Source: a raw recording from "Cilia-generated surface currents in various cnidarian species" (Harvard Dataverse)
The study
The authors filmed live cnidarians of many groups (corals, anemones, octocorals, jellyfish and others), usually three specimens or colonies per species, after applying a concentrated suspension of fluorescent beads, to trace any water movement along the body surface. No treatments or controls are recorded.

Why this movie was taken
It is one of three colonies filmed for this brain coral, whose tissue covers skeletal ridges and valleys (general knowledge). Single-view magnified colour-camera video under red fluorescence lighting. Beads (63-75 µm) are bright dots, clumps or clouds, and discs when out of focus; no tissue stain is recorded and cilia are not labelled. The time of bead application and the colony's orientation are unknown. The round black border is the edge of the optics. About 18 µm/pixel (inferred). Excerpt of 300 frames, 0.1001 s apart, 26.0 to 55.9 s of a 111 s video, overlapping the part the authors tracked; one frame in 3 kept, shrunk 4.5x. Beads may also move by sinking, leftover flow or the animal's own movements, and can stick in mucus; whole-view shifts and focus or brightness changes may come from the camera or operator.

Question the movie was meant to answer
Do beads move along the colony surface, and if so where, in which direction and how fast?

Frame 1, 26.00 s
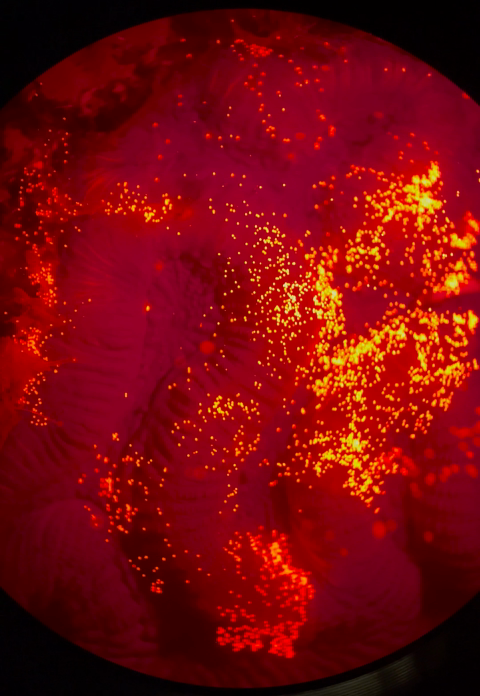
This is a living brain coral, whose polyps share long, winding valleys with several mouths, separated by skeletal ridges. In this species the ridges often carry a groove along the crest. A thin, continuous tissue sheet drapes over the skeleton, and the regular stripes on the slopes here are that tissue lying over the septa, the radial skeletal plates. In other corals, epidermal cilia stir vortices close to the tissue and carry particles toward or away from the mouths for feeding and cleaning (PMC7200650), often with mucus. Symbiotic algae in the gastrodermis probably contribute chlorophyll fluorescence to the tissue's glow.

The beads test whether this surface drives such transport, and along which routes. They are large compared with a cilium, so directed travel would reflect many cells working together, or a mucus sheet being moved.

At this moment the tissue on the slopes looks intact and drawn close over the septa, with no clearly extended tentacles, but along one mottled margin the septal pattern is lost, so tissue there may be damaged or absent. The surface already carries a patchy load: a dense, branching accumulation on one flank, looser scatter across neighbouring slopes and the margin, and a separate cluster near a dark, probably deeper valley. Clumping could reflect mucus binding, ciliary gathering or simply where the suspension landed. Blurred beads lie outside the focal plane, over relief or still in the water. One frame cannot show which beads are moving.

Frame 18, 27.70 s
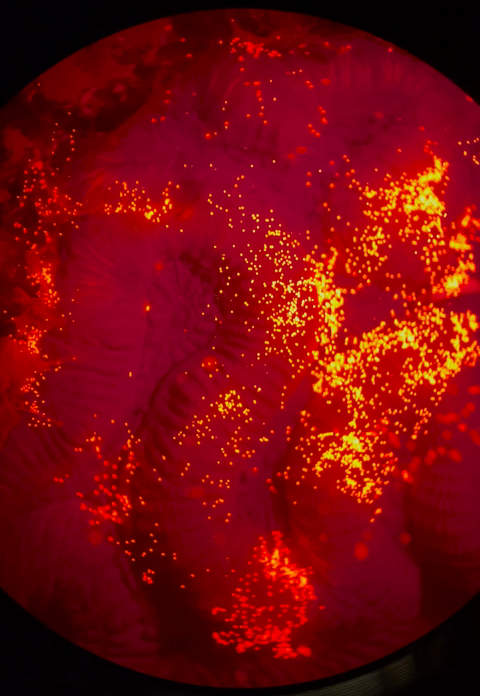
The coral's surface water is already carrying beads along several separate routes. The septal stripes stay in place, and many beads along one margin, plus a single bead beside the central groove, hardly move, so drift elsewhere is not simply a shift of the view. These beads are probably stuck in mucus or resting in near-still water.

On the slope between the winding dark groove and the dense accumulation, headings differ within about a millimetre. A small patch barely moves, beads above it run toward the accumulation, and beads below it run obliquely toward the groove, the quicker ones at 0.2-0.4 mm/s. Beads in the groove creep along it, away from the dark hollow, at about 0.15 mm/s, and others stream off the broad ridge into the deeper cluster at about 0.3 mm/s.

Within the dense accumulation, beads circle a small gap in one sense, clockwise as viewed, at about 0.13 mm/s, so this part is not a rigid mucus raft. In Porites, vortices of up to 0.5 mm lie over beating cilia and vanish when the cilia are arrested (PMC7200650). Cilia could drive this one too, although water passing over the relief is not excluded. Blurred beads beside the accumulation travel at about 0.2 mm/s. No feeding or tentacle response is visible.

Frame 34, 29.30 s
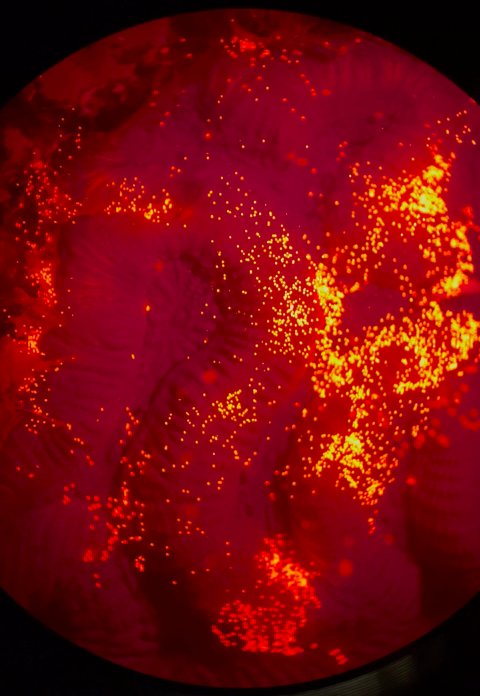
The coral's surface keeps several opposed routes running side by side. On the lower part of the slope, a few beads travel obliquely toward the groove at roughly 0.4-0.5 mm/s, while the bead patch higher on that slope stays almost still.

Beyond the groove, the scattered group fans outward, its fastest beads at about 0.6 mm/s. Some turn down the far ridge at a similar speed, opposite to a small, intact clump that climbs away from the hollow at about 0.2 mm/s. Such opposed motion over short distances fits cilia-driven currents with return flow, or layers at different heights; sinking down one slope would not explain it alone.

One bead stays pinned while a neighbour glides past along the valley side, probably reflecting local mucus attachment. The dense accumulation curls into a more closed loop because its beads keep circling the same spot at about 0.13 mm/s while the gap hardly shifts. Beads still run off the broad ridge into the deeper cluster at about 0.3 mm/s, and a few leave its outer margin. The septal tissue shows no visible contraction that would drive this.

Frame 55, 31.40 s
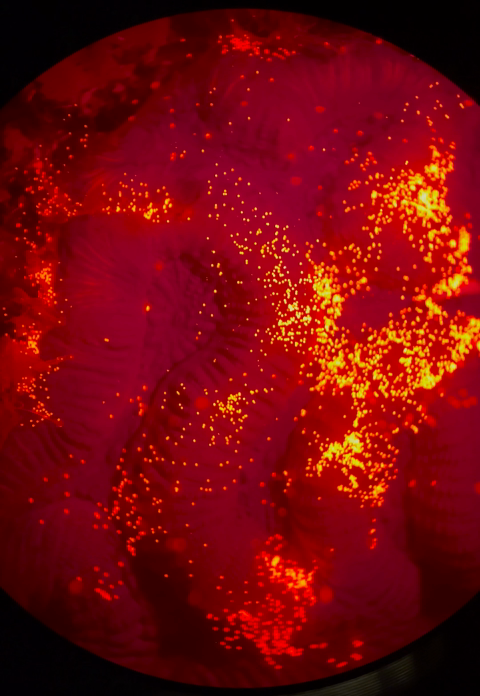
The coral's near-surface beads are not following the water above them. Strongly blurred beads over widely separated slopes share nearly the same heading, roughly along the valley at 0.2-0.3 mm/s, whereas sharper beads close by go elsewhere. Beyond the groove, the small clump travels against that stream at about 0.2 mm/s. Beads that fanned out over the far ridge now descend it at up to 0.6 mm/s and begin to bend back toward the hollow, as the outer limb of a closed cell would. Sharp beads from the lower slope still head obliquely toward the groove, and the pinned bead stays put. This favours layered motion, with cilia probably driving the water near the tissue under a broader flow that could be leftover, convective or a return current.

The dense accumulation's lower loop fills in while its beads keep circling at about 0.12 mm/s, so its outline changes with the flow through it rather than by a sheet curling. The deeper cluster loosens more, its margin spreading into separate beads, probably because weaker binding lets local currents pull it apart. The septal tissue shows no visible contraction.

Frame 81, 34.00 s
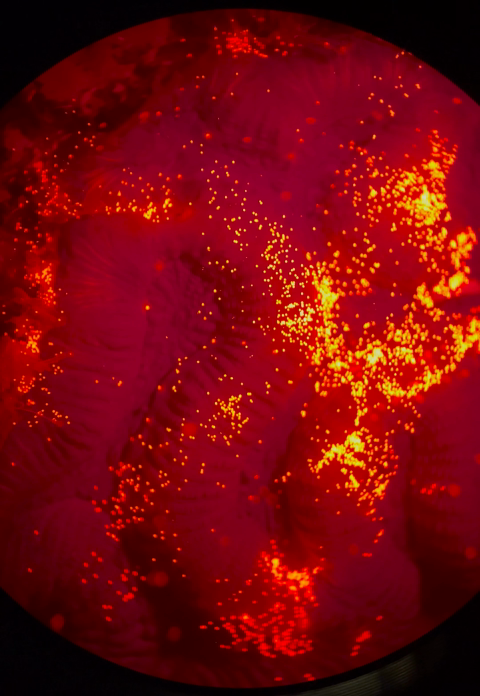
The coral's lower valley holds a second circulating cell. Beads in the groove move along it away from the hollow at about 0.14 mm/s; some fan onto the far ridge, descend it at 0.3-0.5 mm/s and turn back toward the hollow at about 0.2 mm/s. This loop, about 1 mm across, runs counterclockwise as viewed, opposite to the cell in the dense accumulation. In black corals, ciliary flow sometimes forms counter-rotating vortices between neighbouring polyps (PMC13319206), so adjoining ciliary fields could build such a pair here. Sharp beads on the septal slope keep travelling obliquely down toward the hollow's edge, but no mouth is visible and no bead is seen being swallowed.

Strongly blurred beads pass over this cell at 0.2-0.3 mm/s with the heading seen earlier, which strengthens the layered reading. The small clump loosens, so it was only weakly bound. The nearby slope patch and the pinned bead barely move, probably held by mucus or lying in slow water. In the dense accumulation, beads keep circling at about 0.14 mm/s while coarser clumps form in the arc above, as unevenly cohesive mucus might allow. The septal tissue shows no contraction.

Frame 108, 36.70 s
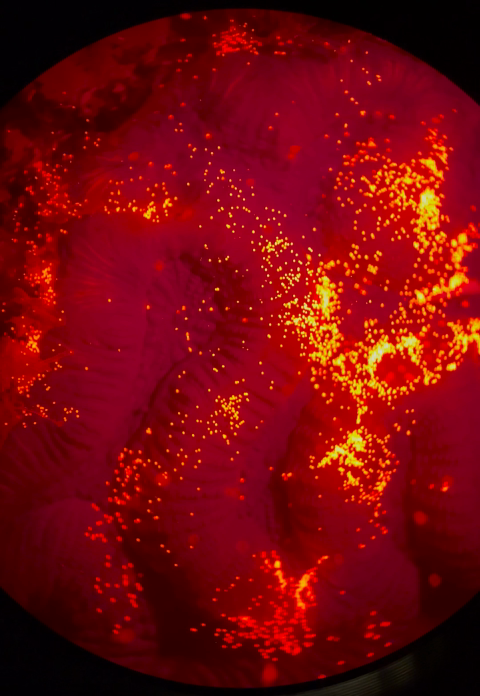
The coral's dense accumulation is being stirred into a ring. A hole 0.6-0.9 mm across clears inside it with a thick rim, while the rim beads circle at about 0.16 mm/s and move outward only about a tenth as fast. The hole is therefore the core of a persistent circulation more than a linked sheet pulled apart from below. Viscosity would damp an undriven eddy this small within about a second, so something keeps powering it: cilia beneath, or the faster water above. An opening mouth is possible, but none is visible. The deeper cluster also draws part of its load into forked strands, so cohesion there is uneven.

Above the tissue, strongly blurred beads follow the central groove toward the hollow at about 0.4-0.45 mm/s, while one over the neighbouring slope moves sideways toward it at about 0.2 mm/s, so this upper stream bends over the relief. Nearer the surface, the groove group still creeps away from the hollow at about 0.1 mm/s, against that stream, and beads that have gone round the far ridge collect beside the hollow. The slope patch and pinned bead barely move, and the septal tissue shows no contraction.

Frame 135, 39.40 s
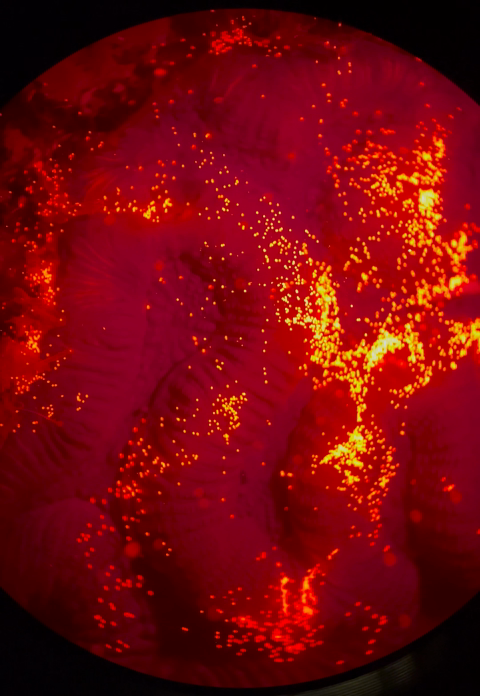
The coral's near-surface water is running against the flow above it along the central groove. A strongly blurred bead passes over the groove group toward the dark hollow at about 0.4-0.5 mm/s, while the upper part of that group moves the opposite way at about 0.1-0.2 mm/s and meets beads on the septal slope. Cilia could drive one layer with the other as return flow, but imposed circulation remains possible.

Beside the hollow, the second cell keeps turning: beads descend the far ridge at up to 0.5 mm/s and re-enter at 0.15-0.2 mm/s. None visibly disappears into a mouth, so the hollow recirculates particles here more clearly than it takes them in.

In the dense accumulation, beads still circle at about 0.13 mm/s. The ring's lower rim, where they move fastest, thins, whereas the upper arc stays compact and is probably where slower, mucus-linked beads gather. The deeper cluster's fork draws into two longer, nearly parallel strands. The slope patch and pinned bead hold position, and the septal tissue shows no contraction.

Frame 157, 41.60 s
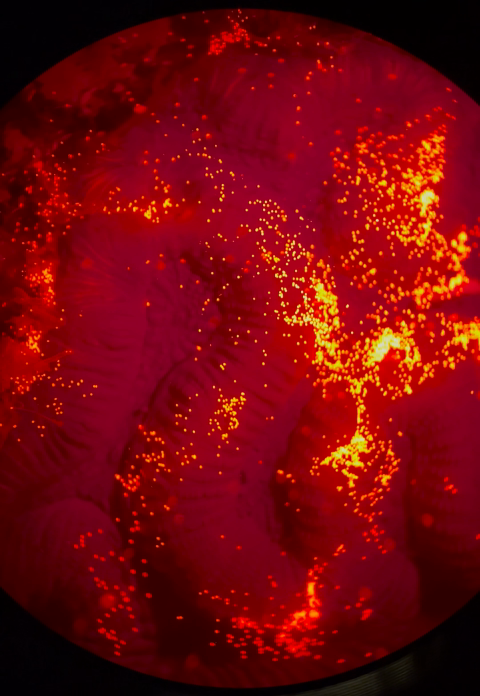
The deeper cluster's mucus-bound load is gathering rather than stretching further. Over about 1.5 s its two strands close a gap of roughly 0.4 mm and become one, leaving looser beads at the base. Nearly all the movement is in the strand nearer the ridge, whose beads are swept down and across at about 0.3 mm/s while the other hardly shifts, so a local current probably folded it over, with elastic mucus perhaps helping it hold together.

Along the broad ridge, two fairly sharp beads travel toward that cluster at about 0.3 mm/s, the same general way as the folding strand, while a pair beside the groove creeps the opposite way at 0.1-0.15 mm/s. A strongly blurred bead keeps passing the groove at about 0.45 mm/s, and fainter ones cross the slope toward it at about 0.2-0.3 mm/s. Opposed routes thus persist within a few millimetres, as local ciliary currents beneath a separate water layer might produce.

In the dense accumulation, the upper patch spreads while the ring's bright arc holds and beads go on circling the gap at about 0.13 mm/s. The slope patch and the bead beside the groove hold position, and the septal tissue shows no contraction.

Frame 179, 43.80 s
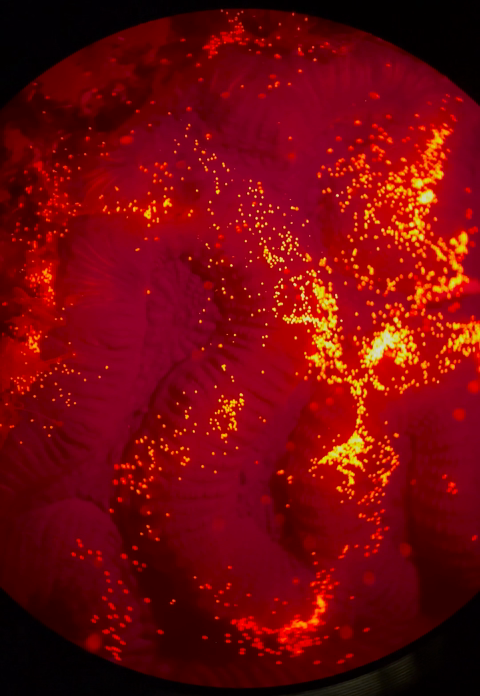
The coral's groove still carries near-surface material away from the hollow while water above moves the other way. A lone, fairly sharp bead crosses out of the hollow at a steady 0.15 mm/s, and beads at the lower groove creep in the same direction at about 0.1 mm/s. A strongly blurred bead nearby heads oppositely at about 0.3 mm/s. On the broad ridge, however, sharp and blurred beads both travel toward the deeper cluster at roughly 0.3-0.4 mm/s, so opposed layering is local, not colony-wide.

Beside the groove, the single bead that had held its place creeps about 0.2 mm along the edge, so its attachment is yielding. On the slope between the dense accumulation and the mottled margin, beads that had mostly moved along the slope now also drift across it, toward the margin, at roughly 0.1 mm/s.

The deeper cluster's joined strand bends into a continuous crescent, so its merger persists, probably through mucus cohesion. In the dense accumulation, a gap opens in the arm nearest the groove, beads keep circling the ring at about 0.16 mm/s, and the thin bridge to the lower clump hardly moves. The slope patch holds its position, and the septal tissue shows no contraction.

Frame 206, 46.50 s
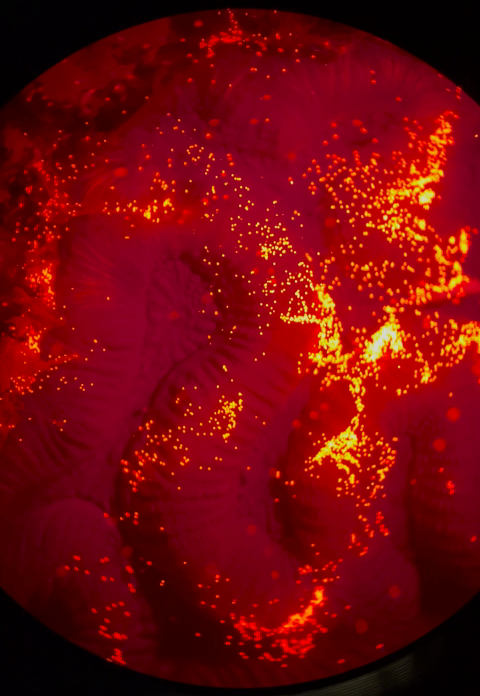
The coral's surface layer keeps redistributing its load in separate local directions. The lone sharp bead leaving the hollow continues at about 0.14 mm/s, while the softer group on the rounded ridge across that hollow drifts the opposite way at about 0.1 mm/s. Strongly blurred beads beside the dense accumulation also run toward the deeper cluster's end of the view, at about 0.3 mm/s. The bead long held beside the central groove comes free and glides away at about 0.3 mm/s, showing that weak attachment, not still water alone, had kept it there.

From the dense accumulation, a broad trail of sharp beads spreads across the slope toward the mottled margin at roughly 0.1 mm/s. Its brightest arch closes into a wedge while beads still circle the gap beside it, and the bridge to the lower clump survives. Mucus probably holds these cores while looser beads are carried off.

The deeper cluster's crescent straightens into an oblique arm, and beads along the arm begin to creep toward the dense accumulation at about 0.06 mm/s as its base frays. A local current is therefore starting to reorganise this load. The slope patch and the pinned bead beside the neighbouring valley hardly move, and the septal tissue shows no contraction.

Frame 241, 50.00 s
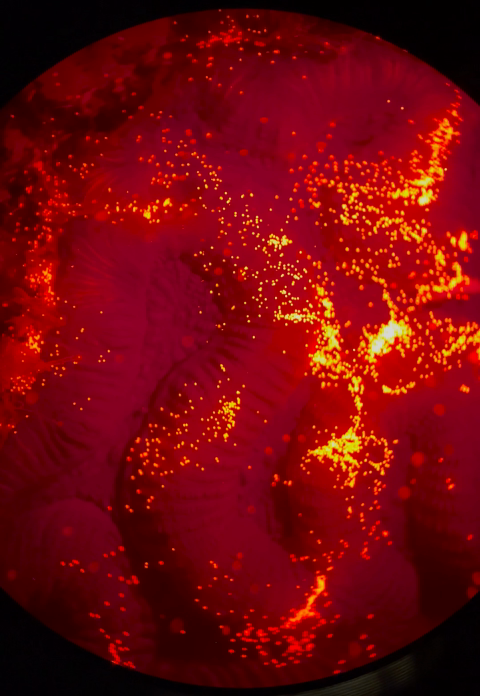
The coral's surface still carries beads against the water above it. At the hollow below the broad ridge, a close pair of sharp beads, probably including the "lone" bead noted earlier, keeps leaving at about 0.14 mm/s. Strongly blurred beads cross the ridge and hollow the other way at roughly 0.2-0.35 mm/s. Two more, beyond the dense accumulation, travel side by side at about 0.3 mm/s, keeping their spacing as coherent water flow would. Such persistence favours transport that is still being driven, probably by cilia beneath a broader stream.

The main stream of loose beads now crosses from the dense accumulation toward the mottled margin: most beads on that slope share the heading, at about 0.1 mm/s, and the leading ones pass onto septal tissue beside the margin. Surface cleaning would look like this, though no mucus sheet is visible.

The groove group drifts onto the neighbouring septa. In the dense accumulation, the bright wedge becomes a rounder mass, and the beaded rim beside it consists of beads in transit at about 0.3 mm/s. The deeper cluster's narrow arm advances about 0.25 mm toward the accumulation while its base scatters further. The slope patch barely moves, and the septal tissue shows no contraction.

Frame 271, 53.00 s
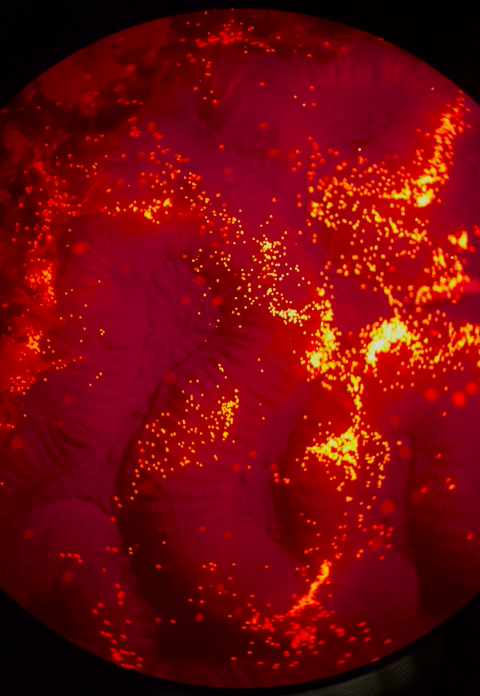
The coral's surface flow is still regional, but sharpness now looks like a weaker guide to height. Across the far upper slope, two fairly sharp beads travel together at a steady 0.55-0.6 mm/s, keeping nearly the same spacing. This is faster than the blurred streams, so pairing sharp beads with slow near-tissue transport cannot hold everywhere. They may ride in water over raised relief.

Past the dense accumulation's lower clump, strongly blurred beads run toward the deeper cluster's end of the view at about 0.3 mm/s, while two sharp beads in the neighbouring valley barely move. The deeper cluster's arm advances about 0.3 mm the opposite way, toward the clump, and the beads at its base follow at about 0.1 mm/s, which fits a local ciliary current or a driven return flow better than recoil of the arm alone.

The stream toward the mottled margin persists at about 0.1 mm/s, and loose beads spread onto the septa at the dark head of the groove. In the dense accumulation, the rim below the bright mass thins, although beads still pass along it in the same sense. The mass opens into an arch and the bridge survives, consistent with patchy mucus cohesion. The slope patch largely holds, and the septal tissue shows no contraction.

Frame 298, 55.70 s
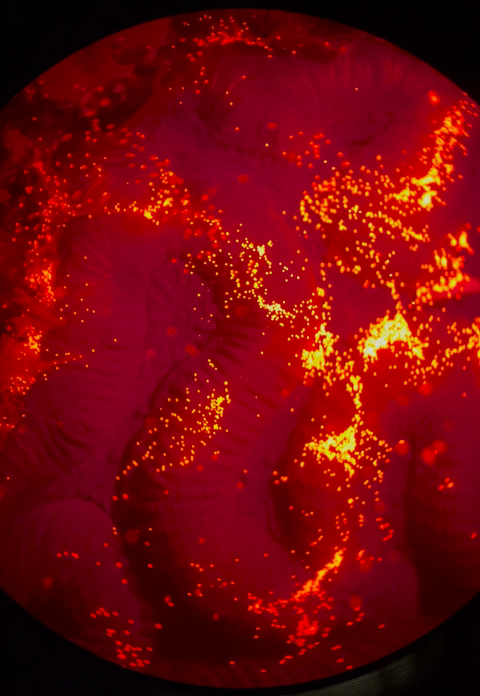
The coral's deeper cluster is being carried toward the dense accumulation's lower clump. Its tip advances steadily by about 0.3 mm, at roughly 0.11 mm/s, the beads at its base follow at about 0.1 mm/s, and sparse sharp beads ahead of it drift the same way. Strongly blurred beads pass beside and over this route in nearly the opposite direction at 0.4-0.5 mm/s, three keeping close formation, as in a coherent water layer. A steady advance with loose beads fits a ciliary current better than mucus recoil alone, although a near-surface return flow under the upper layer could do the same.

Nearly all loose beads on the slope beside the dense accumulation now head for the mottled margin at about 0.1 mm/s, and some spread over the septa at the dark head of the groove. The slope patch beside the dark groove no longer holds: it creeps toward the groove at about 0.1 mm/s, while pinned beads by the neighbouring valley stay put, ruling out a view shift. In the dense accumulation, the arch and bridge persist, so mucus probably still binds its core while looser beads circle below it. The septal tissue shows no contraction, and no bead visibly enters a mouth.

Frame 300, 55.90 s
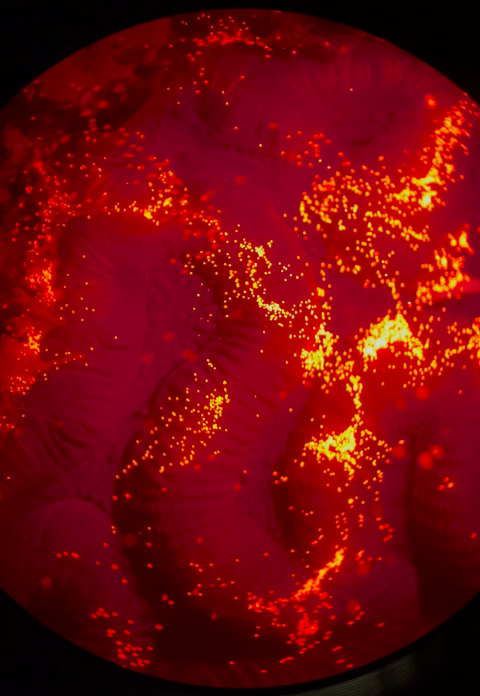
The coral's surface system does not visibly change over these 0.2 s: faster water keeps sliding over a slow, partly mucus-bound load. Strongly blurred beads beside the dense accumulation's lower clump, above the central groove and near the deeper cluster keep broadly similar headings, in line with the 0.3-0.5 mm/s of the preceding seconds. On the far upper slope, a sharp bead still crosses at about 0.6 mm/s, again showing that sharpness alone does not mark the slow near-tissue layer.

The deeper cluster's arm, the slope patch and the dense accumulation's arch and bridge keep their shapes. At about 0.1 mm/s they would shift only some 0.02 mm, so this interval neither confirms nor refutes their continued creep. The septal tissue shows no contraction, and no bead visibly enters a mouth. Regional ciliary transport beneath moving water remains the likelier reading, but externally driven circulation is not excluded without visible cilia or a control.

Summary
The coral's surface carried particles along several local routes at once, while its septal tissue showed no contraction and no feeding response. At 26.0 s the beads lay in a branching accumulation, a deeper cluster and looser slope groups. Beads in one part of the accumulation circled a fixed spot clockwise, at 0.1-0.16 mm/s on average, from the first seconds to the end. A second cell beside the hollow turned the opposite way, clearest from about 31 to 41 s, fed by beads creeping along the groove away from the hollow. Blurred beads overhead moved at 0.2-0.5 mm/s, often against the layer below, though some sharp beads reached 0.6 mm/s. From about 42 s, loose beads on the upper slope turned across it toward a mottled margin. The deeper cluster formed strands, merged them by 41.6 s, and from about 46 s advanced toward the accumulation. In other corals, beating cilia make vortices of similar size, which disappear when cilia are arrested (PMC7200650). Cilia are the likelier driver here, but this is inferred.

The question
Partly answered. Beads do move along the surface, but not in one direction. Many sharp beads and clumps crept at about 0.05-0.2 mm/s, loose ones reached 0.3-0.6, and blurred beads moved at 0.2-0.5 mm/s. The clearest routes are the two opposed circulating cells, the groove away from the hollow, the upper slope toward the margin, and the deeper cluster toward the accumulation. Beads along one margin hardly move and the tissue stays in place, so the view did not shift. The upper water did not slow over 30 s (median 0.24 mm/s at first, 0.35 at the end), and viscosity would stop an undriven sub-millimetre eddy within about a second, so fading leftover motion is an unlikely cause. Near-surface beads crept at similar median speeds (0.06-0.09 mm/s) in the other two colonies. Speeds rest on an inferred scale. Bead height, visible cilia and a still-water or non-living control are missing, so ciliary driving cannot be separated from convection or an imposed flow over the relief. No delivery to a mouth was seen.

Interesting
First, two cells about a millimetre across turned in opposite senses. Individual beads made more than half a turn, which could hold particles near the tissue and mix the water layer against it. Counter-rotating ciliary vortices occur between polyps of black corals (PMC13319206). The circulation is well supported; its cause is uncertain. Side-view tracking, with cilia reversibly arrested, would test it.

Second, the narrow bridge between the accumulation and its lower clump was clear by 34.0 s and barely moved from about 39 s, although beads circled beside it. Mucus may anchor bundles while loose beads are carried off. I am moderately confident in cohesion, less in mucus. Staining mucus, or treating it with a mucolytic, would test this.

Third, the upper slope's stream swung from along the slope to across it, toward the margin where the septal pattern is lost and beads stay put. The share of motion heading that way rose from about 40% to 92%. This could be slow clearance off living tissue onto damaged or bare skeleton without working cilia, or a shift in the water above. Confidence in the turn is high, in its purpose low. Imaging tissue and cilia at the margin, and repeating the bead release, would help.

